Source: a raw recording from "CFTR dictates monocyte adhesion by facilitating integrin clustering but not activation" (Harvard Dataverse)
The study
The authors ask how the chloride channel CFTR, mutated in cystic fibrosis, affects monocyte adhesion. The flow-chamber collection covers three experiment days, with or without the chemokine CCL2 and with 0, 10 or 50 uM CFTR inhibitor.

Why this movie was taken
It is one of many recordings made to compare monocyte behaviour under flow between conditions. Here CCL2 is present and cells were treated with 10 uM CFTR inhibitor (compound and timing not recorded); no addition during the movie is recorded. The paper describes a chamber coated with P-selectin and ICAM-1. The monocytes' source is not recorded for this assay. Greyscale is transmitted light with DIC-like relief, not fluorescence; integrins are not labelled. Dark bands at top and bottom appear to be the channel walls. Flow runs right to left (inferred from motion); shear stress and time since perfusion began are unknown. Single field, 512 x 512 px, about 0.97 um per pixel (inferred). Every third raw frame is shown: 200 frames, 0.3 s apart, 0 to 59.7 s (rate from the authors' sheets), with fixed contrast and no registration or shading correction. 'Rolling' names the assay, not each cell's behaviour. Cell density differs between fields.

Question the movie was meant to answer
How do monocytes move along or stay on the coated surface under flow with CCL2 and 10 uM CFTR inhibitor?

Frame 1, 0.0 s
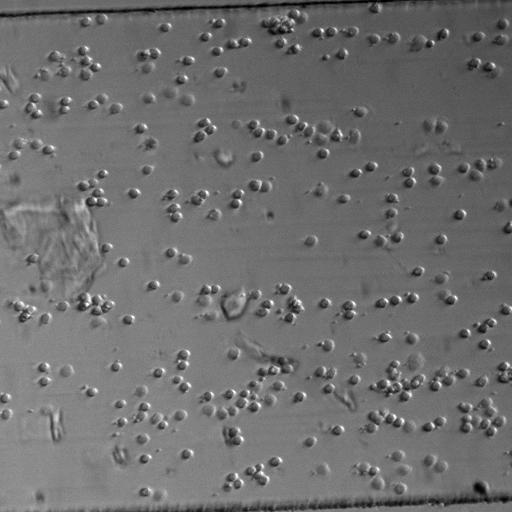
Monocytes in this chamber are working through the first steps of leaving the bloodstream on a stripped-down vessel wall. P-selectin on the coating binds PSGL-1 on the cells through fast, short-lived bonds that let them tether and roll. ICAM-1 is the ligand for the β2 integrins LFA-1 and Mac-1, which hold cells firmly once activated. In other work, CCL2 raises β2 integrin activation on monocytes, which carry its receptor CCR2 (PMC13685610), yet 0.1 s of contact with coated CCL2 did not strengthen a monocytic line's grip on ICAM-1 (PMC3656870), so the switch may need longer contact. Flow tests every bond by pulling on it. The experiment asks whether inhibiting CFTR, here with 10 µM of a compound that is not recorded, shifts the balance between passing, rolling, arrest and release. Integrin state is not labelled, so it must be inferred from how cells move.

The surface is already well populated, with a couple of hundred cells present, so capture probably began before recording. Most are compact and round, about 12 µm across, without an obvious leading edge, so few have visibly polarised to crawl. Others are broader and paler, which could mean spreading, poor health or a different focal height, and some carry small blebs or attached particles. Many sit in clumps and short rows, perhaps because bound cells help catch newcomers. One frame cannot separate arrested cells from slow rollers; displacement over the next seconds will.

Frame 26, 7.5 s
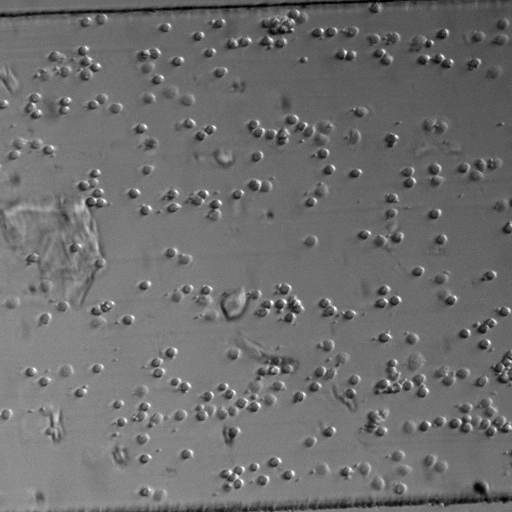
The monocytes have split into two states: most stay held in place, while a minority roll downstream. The holders keep their positions for 7.5 s, as expected from LFA-1 or Mac-1 gripping ICAM-1, although a long selectin-mediated pause could look the same over so short a time. The rollers cover roughly 7 to 40 µm, about 1 to 5 µm/s, presumably as P-selectin–PSGL-1 bonds form in front and break behind. Both kinds share the same flow, often side by side, so the difference probably lies in each cell's bonds or integrin activation, or in local coating.

One roller in midfield overtakes two stationary cells, meets them and slides around to their flank, which supports the idea that bound cells hinder passing ones and build clusters. Clustering does not guarantee retention: beside the large downstream debris, a group leaves within about 4 s and only a few cells remain. Upstream, newcomers arrive and slow on the surface, so the population is turning over.

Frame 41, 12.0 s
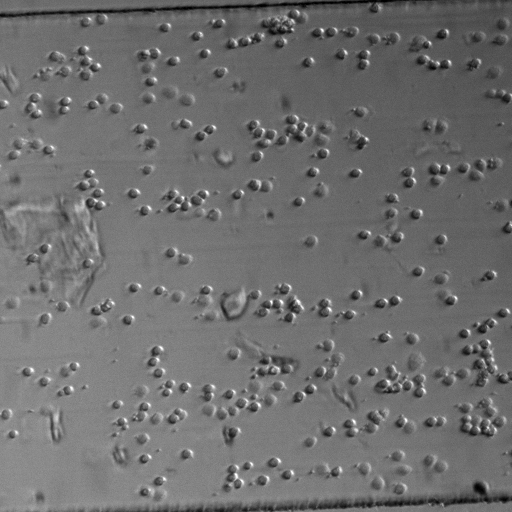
Rolling continues to redistribute the monocytes while the held majority stays put. A loose clump of about ten cells enters from upstream at roughly 4–5 µm/s and stretches into a column beside cells that do not move. Its members advance unequally, so their own bonds to the surface and to each other probably limit each cell's speed.

Contact with a bound neighbour is no guarantee of capture. One roller leaves a stationary pair and travels about 25 µm without dislodging it, and another passes a broad, pale cell that keeps its place. In midfield, a third roller comes up beside a pale cell; whether it stays is not yet clear.

Many pale cells have now held position for 12 s. That makes them unlikely to be drifting above the coating and fits firm attachment, probably through β2 integrins on ICAM-1 with some flattening, though unhealthy, sticky cells remain possible. Rollers exposed to the same CCL2 have not visibly made that switch, but one inhibitor-treated field cannot attribute this to CFTR.

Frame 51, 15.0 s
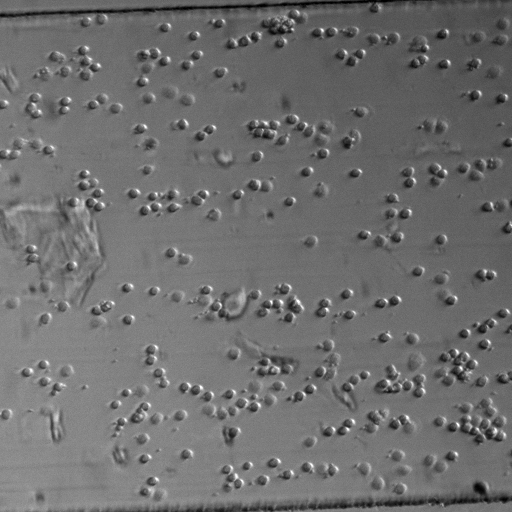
The monocytes' movement looks like a cycle of letting go, skipping and catching again. Low downstream of the dense group near the inlet, one of a side-by-side pair releases after holding for about a second, travels some 20–25 µm within about 0.6 s and lodges next to bound cells, where it still sits 1.5 s later. Its partner does not move. That jump is faster than the 1–5 µm/s rolling noted earlier and suggests its last bonds broke before new ones formed, with recapture by P-selectin or by the neighbours. The stop is too short to show integrin arrest.

The clump that arrived as a column advances about 20 µm more, but its leading cells slow and gather against pale cells that stay fixed. In midfield, rollers close up into a compact row behind a cell that holds its place. Bound cells therefore act as obstacles or sticky sites that delay rollers, which could raise apparent adhesion without any change in integrin activation.

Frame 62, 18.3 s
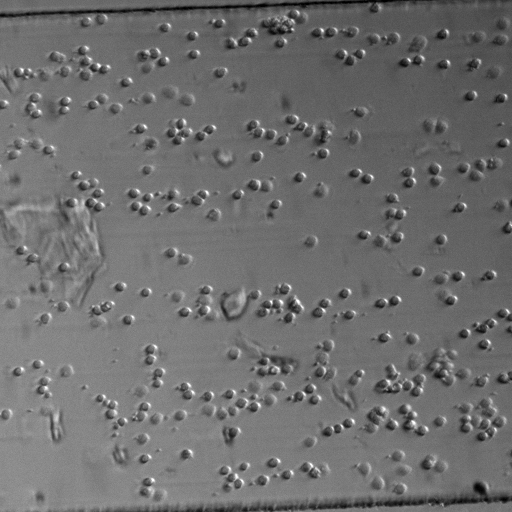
The monocytes now release and recapture in small groups, so cell–cell contact probably helps set who leaves. From the lower dense group near the inlet, a few cells gather at 17.1 s around a cell that stays fixed, then skip some 25 µm together in about 0.6 s to reach other bound cells. The fixed cell remains, so bound neighbours delay rollers but do not necessarily keep them. In midfield, about half of the compact row has gone, and by 16.8 s a cluster has formed some 70 µm downstream around an existing cell. These are probably the same cells, still together 1.5 s after capture.

The rosette above the lower group advances about 17 µm more slowly, packs tighter and blurs at the end, perhaps as its cells ride over held, pale ones. Cells raised off the coating have fewer surface bonds and feel more drag, which could favour joint release. In other work, leukocytes also bind each other through L-selectin and PSGL-1, but that is untested here.

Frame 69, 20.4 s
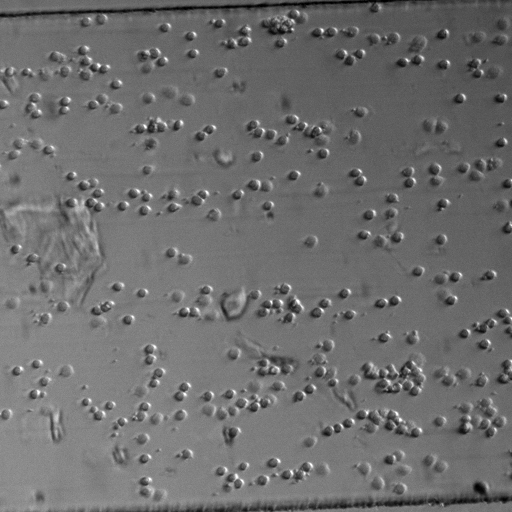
The stacked rosette comes apart in two stages, and pale cells remain where it sat. That supports the earlier guess that its cells were riding over firmly held monocytes, probably with few surface bonds of their own. Its leading cells skip some 20 µm within about 0.3 s and reach the dense group just downstream. The trailing cells lag over the pale cells, then follow between 19.8 and 20.1 s. The pale cells keep their places while others pass over them, which fits strong attachment, probably β2 integrin on ICAM-1 or nonspecific stickiness. The dense group has grown by interception, without showing that the arrivals have arrested.

In midfield, the cluster caught near 16.8 s holds for over 3 s, then most of it jumps about 20 µm between 20.1 and 20.4 s and meets another bound cell; one member stays. Its pause was therefore probably a temporary selectin or cell–cell hold. Sharing a release also suggests the cells pull on one another. Nearby single rollers still travel at only about 5–7 µm/s.

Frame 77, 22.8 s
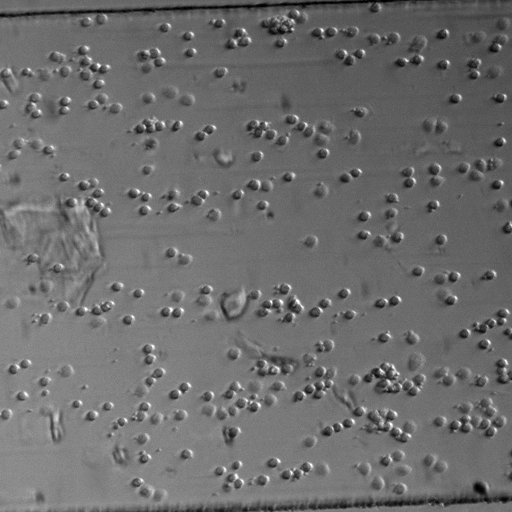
The dense group near the inlet proves to be another waypoint, as the last note allowed. Two or three of its leading cells peel off, travel about 20 µm by 21.3 s and pause beside a pale cell. After 21.9 s they skip roughly another 20 µm and lodge by a bound pair downstream, while the pale cell stays behind. Such brief holds fit selectin or cell–cell bonds better than integrin arrest, though the final stop is too recent to classify.

The trailing cells meanwhile close forward into a tight, stacked rosette, uncovering another broad, pale cell that has not moved. The group just below does much the same more slowly, bunching behind a short row of three cells that stays fixed. Crowding therefore seems to exchange surface bonds for neighbour contacts, probably setting up the next joint release.

Pale cells are not uniformly anchored: one blebbed example, still until 21.9 s, has slipped 8–10 µm by 22.5 s, so some are held only weakly.

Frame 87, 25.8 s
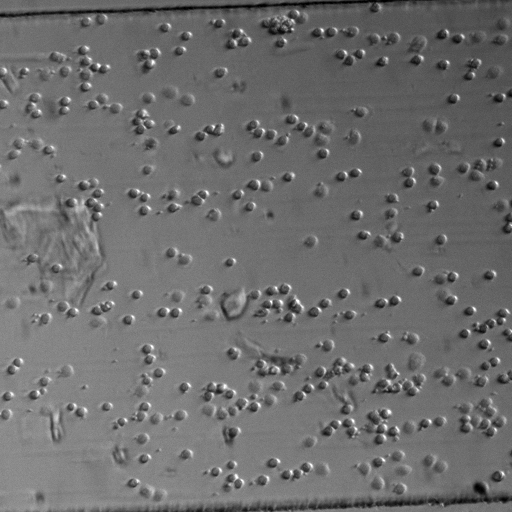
The crowded rosette near the inlet does release as a group, supporting the idea that stacked monocytes trade surface bonds for neighbour contacts. Its top cells loosen by 23.4 s, move about 25 µm by 23.7 s, then slow to roughly 10 µm/s as they meet bound cells downstream. A lower row and a small stack stay behind, so the group splits by how well each member is held, probably through its own grip on the coating.

A smaller group repeats the relay farther downstream: it pauses beside a pale cell at 24.3 s and, by 25.2 s, has skipped about 40 µm to another cluster. The pale cell stays, so its contact delayed but did not retain them.

Capture directly from flow is also visible. A lone monocyte appears on open coating in midfield between 24.3 and 24.6 s, then rolls at only a few µm/s, probably on P-selectin–PSGL-1 bonds. Bound neighbours are therefore not required for tethering, and this cell has not arrested.

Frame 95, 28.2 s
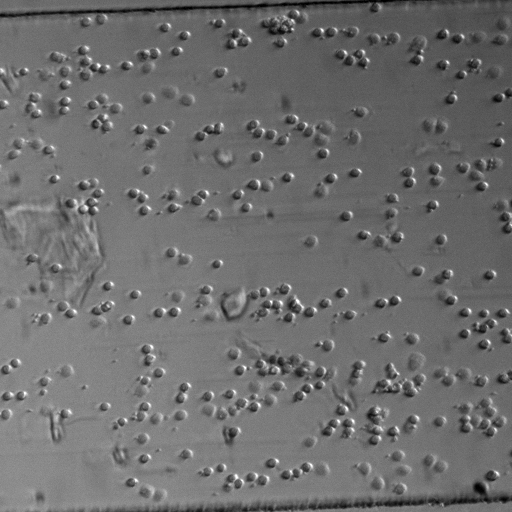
Monocytes keep being relayed between bound neighbours, and newly arrived cells can load onto a held group. In the lower midfield, several cells release just after 25.8 s, travel about 20 µm by 26.7 s, and bunch behind a row of bound cells. By 28.2 s some appear to overlie that row, while one cell lies about 17 µm downstream. It may have passed over the row or been pulled from its front; most of the row stays, so extra load does not dislodge it all.

Downstream, about a quarter of the way in from the upper wall, a three-cell cluster holds until about 27.0 s and then moves roughly 40 µm together, leaving one former neighbour fixed. Another cell departs and exposes a pale one beneath, again suggesting that some "clustered" cells were resting on others rather than gripping the coating.

Not every arrival moves on. Upstream, near the upper wall, a lone roller reaches three held cells by 27.0 s and stays beside them, although a hold this short could still be a pause. The lone midfield monocyte keeps rolling at about 5 µm/s without arresting, despite CCL2. That fits continuing selectin bonds without sufficient integrin engagement, though the role of CFTR inhibition cannot be judged here.

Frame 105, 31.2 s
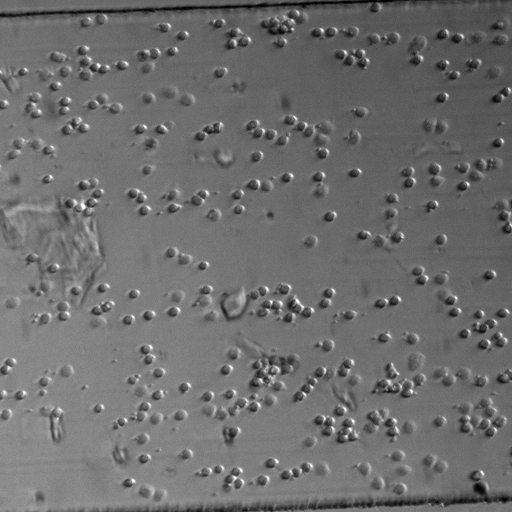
Stacked monocytes keep sliding off held neighbours without pulling them loose. In the lower midfield, the overlying cells bunch into a rosette by 28.8 s, pause, then move about 20 µm by 30.3 s along the flank of the bound row and pack at its downstream end. The row largely stays, so its own bonds withstand this extra drag.

A single cell shows the step clearly: it sits over a pale monocyte until 29.7 s, slips about 12 µm off it within 0.6 s, then slows as it reaches a bound neighbour. The pale cell stays, which favours strong attachment underneath, by β2 integrin or nonspecific stickiness, and only a weak hold between the two cells.

Downstream, the trio that released near 27.0 s shifts another 25 µm or so as one unit and remains together, so contacts between its members probably outlast their bonds to the coating. Single rollers elsewhere still cover only 11–18 µm in 3 s, with no new switch to arrest evident.

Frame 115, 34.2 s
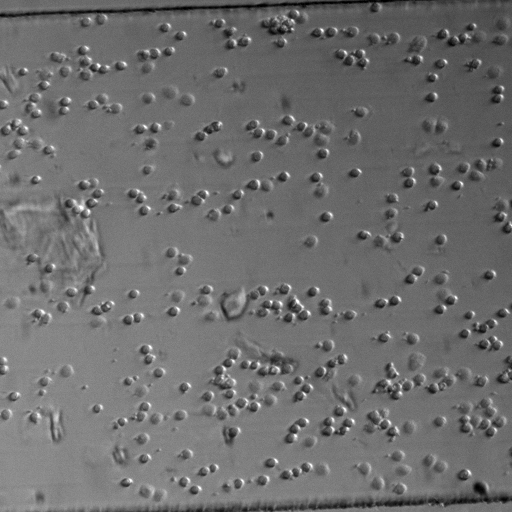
Single-cell and group relays continue, with firmly held monocytes acting as brief stops. A newcomer from upstream overlaps a stationary midfield pair by 31.8 s, emerges at its downstream end by 32.7 s and lingers there for about a second. By 34.2 s it has probably skipped some 35 µm to another bound cell. The pair stays, so its surface grip survives the passage while the newcomer's hold fails, consistent with brief selectin or cell–cell bonds.

The rosette on the lower-midfield debris likewise slides off, uncovering pale cells and leaving a row in place. Its stacked members move about 40 µm overall and repack against another pale cell. From the group below, three cells break away after 32.7 s and stop beside a pale cell while the rest close up.

Farther downstream, three touching cells travel nearly 60 µm while keeping much the same arrangement, strengthening the idea that contacts between cells can outlast those with the coating. Capture remains frequent, but stable arrest of these travelling cells is not evident.

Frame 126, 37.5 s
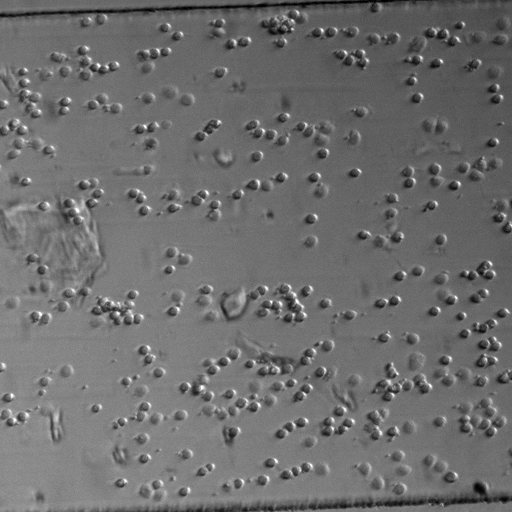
Monocytes are now reaching the surface in batches, and bound cells intercept them. Near the inlet, a lone cell that has held its place since the start gains three companions by 35.4 s. The rosette stays together for about 1.5 s; two newcomers then slip past it downstream while the held cell does not move, so the anchor detains them without being dislodged. A larger batch appears just downstream of the midfield debris at 35.7 s and, by 36.0 s, packs against bound cells, more than doubling that group. The nearest group upstream kept most of its cells, so these were probably delivered by flow, perhaps already aggregated, rather than relayed. They keep creeping forward, as expected from selectin or cell–cell holds rather than integrin arrest.

The stacking pattern also repeats. In the lower upstream part of the field, a compact pair slides about 17 µm off pale cells and joins the next group by about 35 s, while the pale cells stay. Single rollers still cover 14–21 µm in 3.3 s. Local density therefore rises here by interception, with no visible new arrest, so counting cells would overstate firm adhesion.

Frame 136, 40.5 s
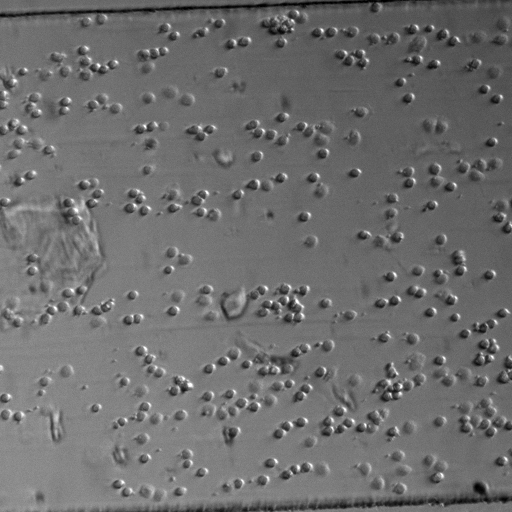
The large intercepted batch leaves almost as quickly as it came, confirming that it never switched to stable arrest. Just downstream of the midfield debris, the monocytes bunch into a blurred stack by 38.1 s, spread against neighbours, then skip roughly 40 µm between 39.0 and 39.6 s. They lodge around bound cells near the outlet, and by 40.5 s most have moved on, probably out of view. A nearby pair and a pale cell remain where they were, so their grip withstood the batch's arrival and departure; a short trail of cells also lags behind. Brief selectin and cell–cell holds explain this better than integrin arrest.

Stacking does not always mean fast release: in the lower midfield, a tight rosette advances only about 15 µm in 3 s, most of it early, so some members probably still hold the coating. Several lone rollers cover 7–10 µm, about 2–3 µm/s, showing how continuous surface bonding slows cells compared with the group skips.

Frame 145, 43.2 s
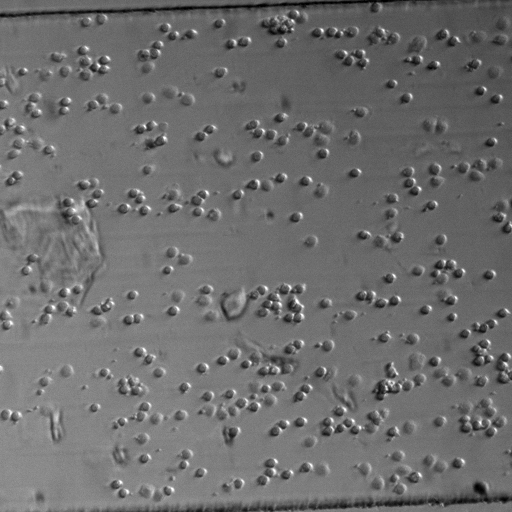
The lower-midfield rosette now gives way, so its slow advance was a delay before release, not arrest. The monocytes first shift to a bound cell just downstream by 42.0 s. Between 42.6 and 43.2 s most then move on to a pale cell, about 50 µm in all. One cell remains near the starting site, which fits the earlier guess that some members gripped the coating better than others.

Upstream, two touching monocytes that had barely moved jump about 25 µm together between 42.3 and 42.6 s, meet a bound pair and pass beyond it by 43.2 s. The bound pair stays, so its hold outlasts a brief collision that barely delays the travellers.

Not every stack is released: cells in the rosette beside pale cells in the lower upstream field bunch at its downstream edge but stay. A nearby stack that reached bound neighbours by 40.8 s also remains there 2.4 s later, too briefly to establish integrin arrest. A midfield single roller still manages only about 3 µm/s.

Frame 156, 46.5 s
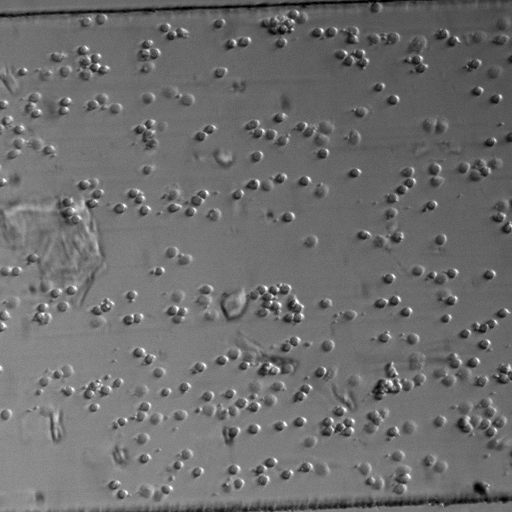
Paired and stacked monocytes keep losing their surface hold together. In midfield, two touching cells leave a bound pair, travel about 55 µm between 43.2 and 43.8 s, pass a single held cell and load onto the dense group beside the debris by 44.4 s. Most of that distance falls within 0.3 s, well over 100 µm/s, with both cells still in contact, so they were probably free of the coating but joined to each other. Single rollers mostly cover only 5–13 µm over the whole interval, about 2–4 µm/s, presumably braked by continuous P-selectin–PSGL-1 bonding.

The rosette that had just reached a pale cell holds for little more than a second, then moves about 30 µm by 45.0 s and strings out. Upstream, two cells peel off a cluster, sit over another pale cell at 45.3 s and are gone by 45.6 s. Both pale cells stay, reinforcing that they anchor well, by β2 integrin or nonspecific stickiness, yet only briefly detain cells riding over them.

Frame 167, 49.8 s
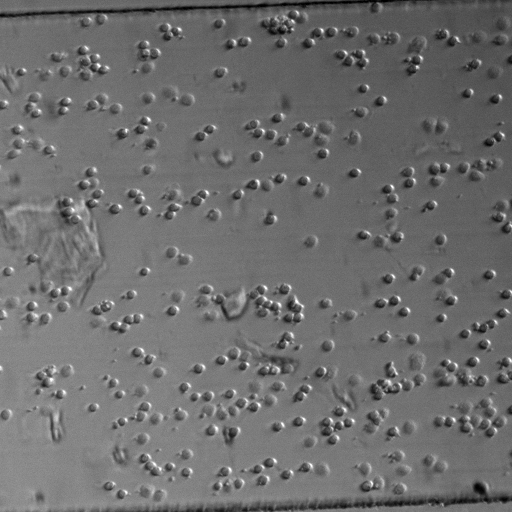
The stacked monocytes repeat the pause-and-skip cycle, with the fast step confined to a short window. A rosette in the lower downstream region barely advances until 48.0 s, blurs as it lets go by 48.6 s, and ends about 50 µm onward at 49.8 s. The broad, pale cell it passes stays anchored, so the earlier hold was probably selectin or cell–cell bonding rather than integrin arrest.

Downstream of the midfield debris, a small group splits: two cells reach a held pair about 25 µm away by 47.1 s, while one former neighbour stays. The arrivals wait beside the pair for some two seconds, then slip around its flank between 49.2 and 49.8 s. The pair holds, presumably through stronger surface bonds.

A single monocyte crosses the debris itself, at roughly 12 µm/s, and comes off beside pale cells, so not every stop or passage need reflect the coating. The faster lone rollers on open coating still manage about 4–5 µm/s, but one midfield cell that rolled until about 40 s has barely moved since, so a roller can stop for many seconds without a neighbour to lean on.

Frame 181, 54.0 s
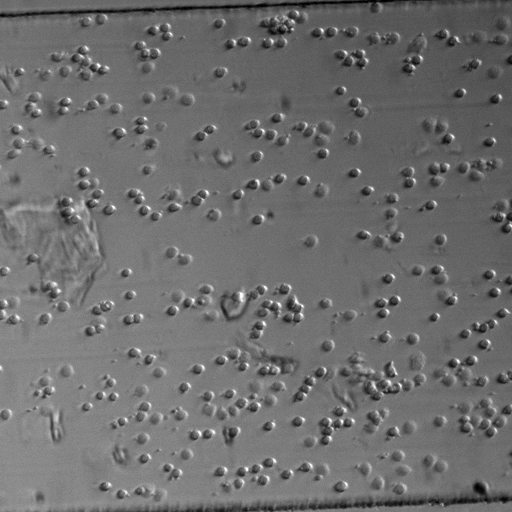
Crowding again precedes a joint release, this time in the lower upstream field. Monocytes gather into a rosette over held cells by 51.3 s and barely move until 51.9 s. They creep about 30 µm as a blurred stack by 53.4 s, then skip roughly 50 µm by 54.0 s, smearing onto the next dense group. The broad, granular pale cell and the row they pass stay put, so their grip on the coating, by β2 integrin or nonspecific stickiness, outlasts the travellers' probable selectin and cell–cell holds.

Interception also works one cell at a time. A monocyte skips about 40 µm to a short lower-midfield row by 51.3 s and is still there almost 3 s later, a longer hold than many stops but not proof of arrest.

Two lone rollers in the upper part of the field cover 22–25 µm, about 5–6 µm/s, and one reaches a pale cell; a midfield roller manages only 3 µm/s. A few former rollers have now made longer stops on open coating: the midfield cell that halted near 40 s and another that slowed to a halt by about 45 s are both still in place. That is what CCL2-driven β2 activation should produce, although a long selectin hold could look the same.

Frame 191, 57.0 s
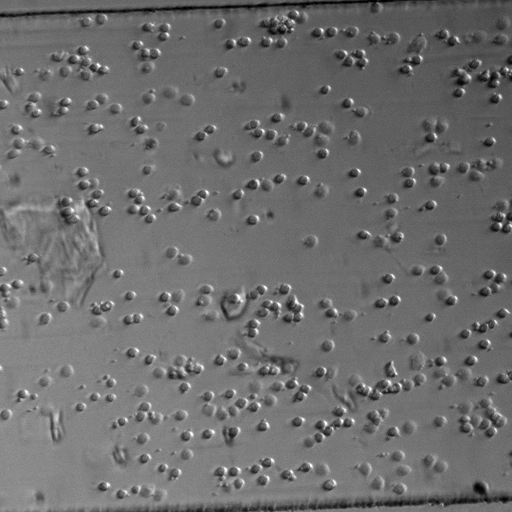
Stacked monocytes again fail to hold where they land. The group that smeared onto the dense cluster splits by 54.6 s: some cells gather at the lower midfield debris, others form a column across a pale cell. Both groups are largely gone by 55.5 s, while the pale cell and part of the nearby row stay. At 55.8 s a rosette is packed against bound cells just downstream of the debris. Only 0.3 s separates the two sightings, so most are probably the same cells recaptured, though fresh arrivals cannot be excluded. The rosette barely moves until 56.4 s, then skips about 45 µm by 57.0 s to pale neighbours, again suggesting brief selectin or cell–cell holds.

Supply from upstream continues: around seven monocytes arrive near the upper inlet by 56.1 s, and some reach a held cell farther on by 57.0 s. Lone rollers still cover only 5–17 µm in 3 s, presumably braked by P-selectin–PSGL-1 bonds. One reaches a pale pair, too recently to tell arrest from a pause.

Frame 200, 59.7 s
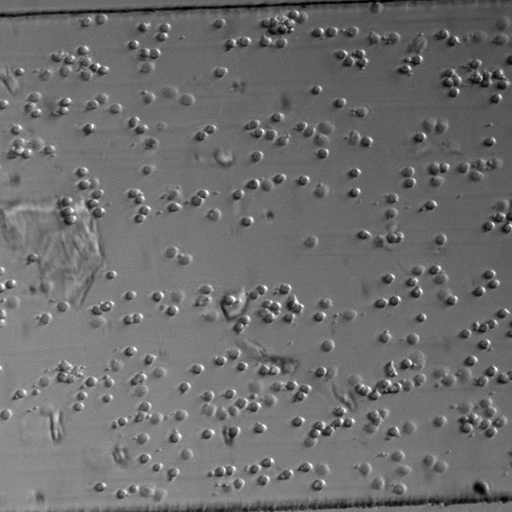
Monocytes end the minute still being passed between held cells, with only a minority of rollers having made a lasting stop. The lower-midfield rosette skips about 40 µm by 57.6 s, slows, then jumps again before 59.4 s, roughly 110 µm in all. It packs over a pale cell near the outlet, leaving other pale cells in place and at least three of its own members strung out behind, so the travellers also differ in how readily they re-bind.

The relay also works one cell at a time. Two monocytes leave the same upstream group at different moments, each crossing about 40 µm to the same pale group, where they slow and edge around its flank. That repeat favours bound cells as capture sites. Another monocyte crosses the granular pale cell at about 12 µm/s without dislodging it.

Lone rollers mostly cover 6–11 µm, about 2–4 µm/s, consistent with P-selectin–PSGL-1 bonding. Many stationary cells may be integrin-held on ICAM-1. Most were in place before recording, but at least ten rolled in during the minute and have now held for 10 s or more. Only comparison with untreated fields could reveal what CFTR inhibition changes.

